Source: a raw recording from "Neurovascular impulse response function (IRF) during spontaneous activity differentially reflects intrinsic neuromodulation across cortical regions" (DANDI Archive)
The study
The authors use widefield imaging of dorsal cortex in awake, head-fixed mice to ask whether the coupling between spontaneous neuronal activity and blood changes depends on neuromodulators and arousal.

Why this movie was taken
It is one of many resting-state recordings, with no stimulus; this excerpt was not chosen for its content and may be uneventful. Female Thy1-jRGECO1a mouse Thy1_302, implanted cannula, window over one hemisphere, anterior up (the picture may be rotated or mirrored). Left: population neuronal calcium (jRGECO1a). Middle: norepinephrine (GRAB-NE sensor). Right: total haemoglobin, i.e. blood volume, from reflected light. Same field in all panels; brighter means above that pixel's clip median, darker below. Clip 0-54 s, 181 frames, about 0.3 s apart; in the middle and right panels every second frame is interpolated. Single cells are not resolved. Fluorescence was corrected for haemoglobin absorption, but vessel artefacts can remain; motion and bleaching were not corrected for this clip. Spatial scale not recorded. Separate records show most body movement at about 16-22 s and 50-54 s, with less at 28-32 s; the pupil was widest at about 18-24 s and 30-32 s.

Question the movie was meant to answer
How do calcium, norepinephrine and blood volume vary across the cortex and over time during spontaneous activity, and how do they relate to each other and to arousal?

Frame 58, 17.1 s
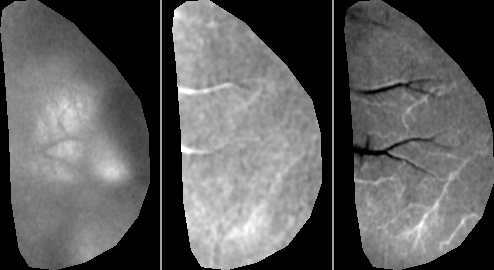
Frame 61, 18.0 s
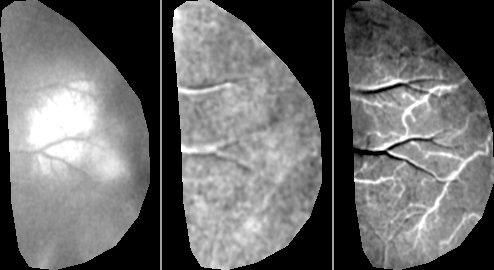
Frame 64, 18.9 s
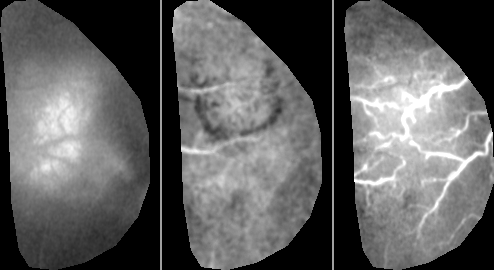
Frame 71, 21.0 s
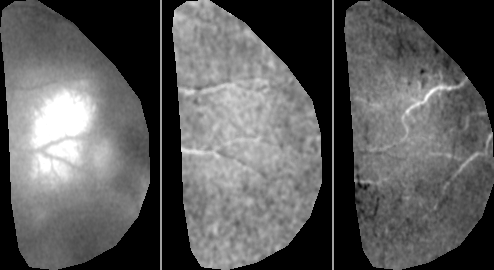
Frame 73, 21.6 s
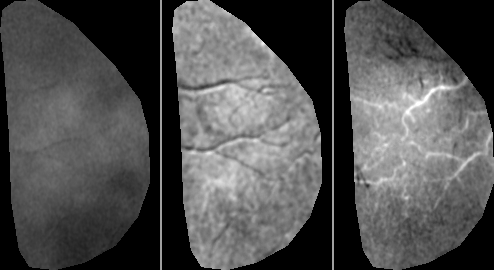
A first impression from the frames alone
Posterior cortex often fires alone shortly before a central burst. Frames: a posterior focus stands out while central calcium is low or in a lull at 15.3, 19.8, 47.7 and 52.2 s. Central bursts follow at about 16.5-17.1, 20.4-21.0, 48.6 and 52.8 s. The notes treat these as separate local bouts. Inference: a posterior-to-central sequence could reflect a visual or eye event, a state-transition signal or association input that precedes motor drive. Posterior foci at about 41.7 and 45.9-46.5 s were not followed promptly by a strong central burst, and no clear lead is shown for 29.1 s, so any link is probabilistic. Chance alternation is possible.

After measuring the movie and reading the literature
Back of cortex sometimes fires before central bursts
In one mouse, the back of the cortex once clearly lit up alone about a second before a large movement-time burst in the middle of the cortex, and a weak tendency of this kind recurred in another recording of that mouse, but two other mice did not show it reliably and one ran in the opposite order.

What counts against the claim comes first. The reader's two refutation tests came out mostly against it: raw posterior calcium is no higher before central bursts than at other times (p 0.59), and regressing out global signal abolishes the lag, although that also removes shared signal. Alignment to eye, whisker and body video cannot be done here.

Large central bursts, probably limb and trunk sensorimotor, follow body movement (r 0.87 in 2 s bins). Of four named posterior foci, one is clear. At 15.3 s posterior calcium reaches 4.9% dF/F while central cortex is at -0.4; it fades, and the largest bout starts 1.2 s later. The 47.7 s focus is weak, and raised blood volume and slight vessel motion make it doubtful. At 19.8 and 52.2 s central cortex is itself at 4-5%, so the posterior is not alone. Three of six bursts show a posterior lead; three are simultaneous. 'Often' and 'alone' are too strong.

A tendency remains. Lag asymmetry favours posterior (p 0.006), and posterior excess during central quiet is followed by a strong burst in 46% of frames against 16% base, unlike other regions. But this is 3 of 6 independent runs, and it is not significant without 15-23 s.

It is supported in 1 of 4 other movies: a second recording of the same mouse (asymmetry p 0.019; 54% vs 13% of frames; 3 of 9 runs), which also shows a posterior pulse at 14.7 s before a central burst. A third recording of that mouse is weak, mouse 332 gives mixed tests, and mouse 335 has the opposite lag. The claim covers one mouse only.

Processing is unlikely to have made the 15.3 s pulse. It lasts three frames, does not follow vessels, and blood volume rises only afterwards. Spatial smoothing and median subtraction cannot create a lag. Keeping every third calcium frame can hide shorter leads and brief events, and a 54 s excerpt of a 900 s recording leaves very few events; it limits the statistics and could make chance order look regular.

The simplest account, untested, is that a movement or arousal bout engages visual cortex early and briefly and sensorimotor cortex for as long as the body moves. The nearest paper opened, PMC5883328, shows transient V1 and steady limb-motor depolarisation around running. Left as new is a separate posterior calcium pulse before a central burst, with one clear instance here. Saccade input is a possible trigger (PMC9534749). Posterior drive is not supported, because prediction runs both ways here.

The source paper could not be opened; its record does not mention activation order. Onset-aligned averages at 10 Hz over all runs, with eye and body video, in several mice would decide it.

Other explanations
1. Chance alternation with a few strong examples, about 25%. For: 3 of 6 runs hit here and 3 of 9 in 820; significance here depends on 15-23 s; results vary with definitions (p 0.012-0.26); many tests were run without correction. Against: the posterior map peak and frame hit rate recur in 820, and no other ROI predicts (p 0.06-1.0 across both movies).
2. Separate eye or visual events (saccade, blink, light change) near bout onset, about 15%. For: the 15.3 s pulse is brief and distinct; V1 responds to saccades on a grey screen (PMC9534749). Against or missing: no eye-position trace, so untested; overlaps with the best explanation.
3. Posterior activity driving or gating the central burst, about 5%. For: past posterior signal improves prediction of central in the main movie (p 0.007) and in 878 (p 0.007, 0.026). Against: the reverse is equally significant in the main movie (p 0.007) and one-way in 894; 820 p 0.24, 828 p 0.26; a shared driver is not excluded.
4. Haemodynamic, vessel or motion contamination, about 5%. For: at 47.7 s HbT is raised and vessel edges move. Against: at 15.3 s posterior HbT is -0.3 uM and rises only about 1 s later; the focus does not follow vessels.

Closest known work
Nearest opened: PMC5883328 (passages; Effects of Arousal on Mouse Sensory Cortex Depend on Modality). Voltage imaging of several areas against running: V1 and auditory cortex depolarise transiently at bout onset, then hyperpolarise; limb motor cortex is steadily depolarised. Same: area-specific timing around bouts, with early transient V1. What is left as new: a posterior-only calcium pulse, separate from and before a central burst, in a resting mouse; one clear instance here.
PMC10120783 (opened, passages): widefield calcium at locomotion onset; a ramp in activation and connectivity before spontaneous starting. Same: cortex active before movement. Differs: no posterior-first sequence in the passages read.
PMC9534749 (opened, passages): V1 responds to saccades on a grey screen, with pulvinar input. A candidate source of a posterior pulse; no central burst.
PMC10238096 (opened, passages): ACh and NA axons rise before walking. Differs: axons, not cortical calcium order.
PMC10506534 (opened, passages): saccade-responsive visual neurons. Differs: no sequence with sensorimotor cortex.
PMC11136495 (opened, passages): two-photon pan-cortical imaging aligned to behaviour; no sequence in the passages read.
PMC7375907 and PMC5910292 (cortex-wide motifs; infra-slow propagation in mouse): tried, not in the open collection; the likeliest places for prior reports.
PMC8385384 (opening only): optical-flow mapping of widefield wavefronts.

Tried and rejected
- Raw posterior calcium before central onsets: no excess (p 0.59).
- Peak pre-burst level by region: posterior not above frontolateral or central in the main movie; it is highest in 820 (1.1 vs 0.55 and 0.29 SD).
- Two-way predictive (Granger-type) tests as evidence of drive: both directions in the main movie, neither at p<0.05 in 820 and 828, opposite one-way results in 878 and 894.
- Rise-only correlation: largest at zero lag in every movie.
- Other ROIs as predictors: none significant. This removes the 'posterolateral' part of the claim.
- Norepinephrine as a leading signal: posterior NE is near or below baseline at 15.3 s and rises from about 16.5-16.8 s; every second NE frame is interpolated.
- 820 at 18.3 s (-11.9 s) is a threshold artefact on a falling signal and was ignored.
- Not run: event-level permutation, 10 Hz raw alignment to eye and body video, and other runs. The last two need data not available here.

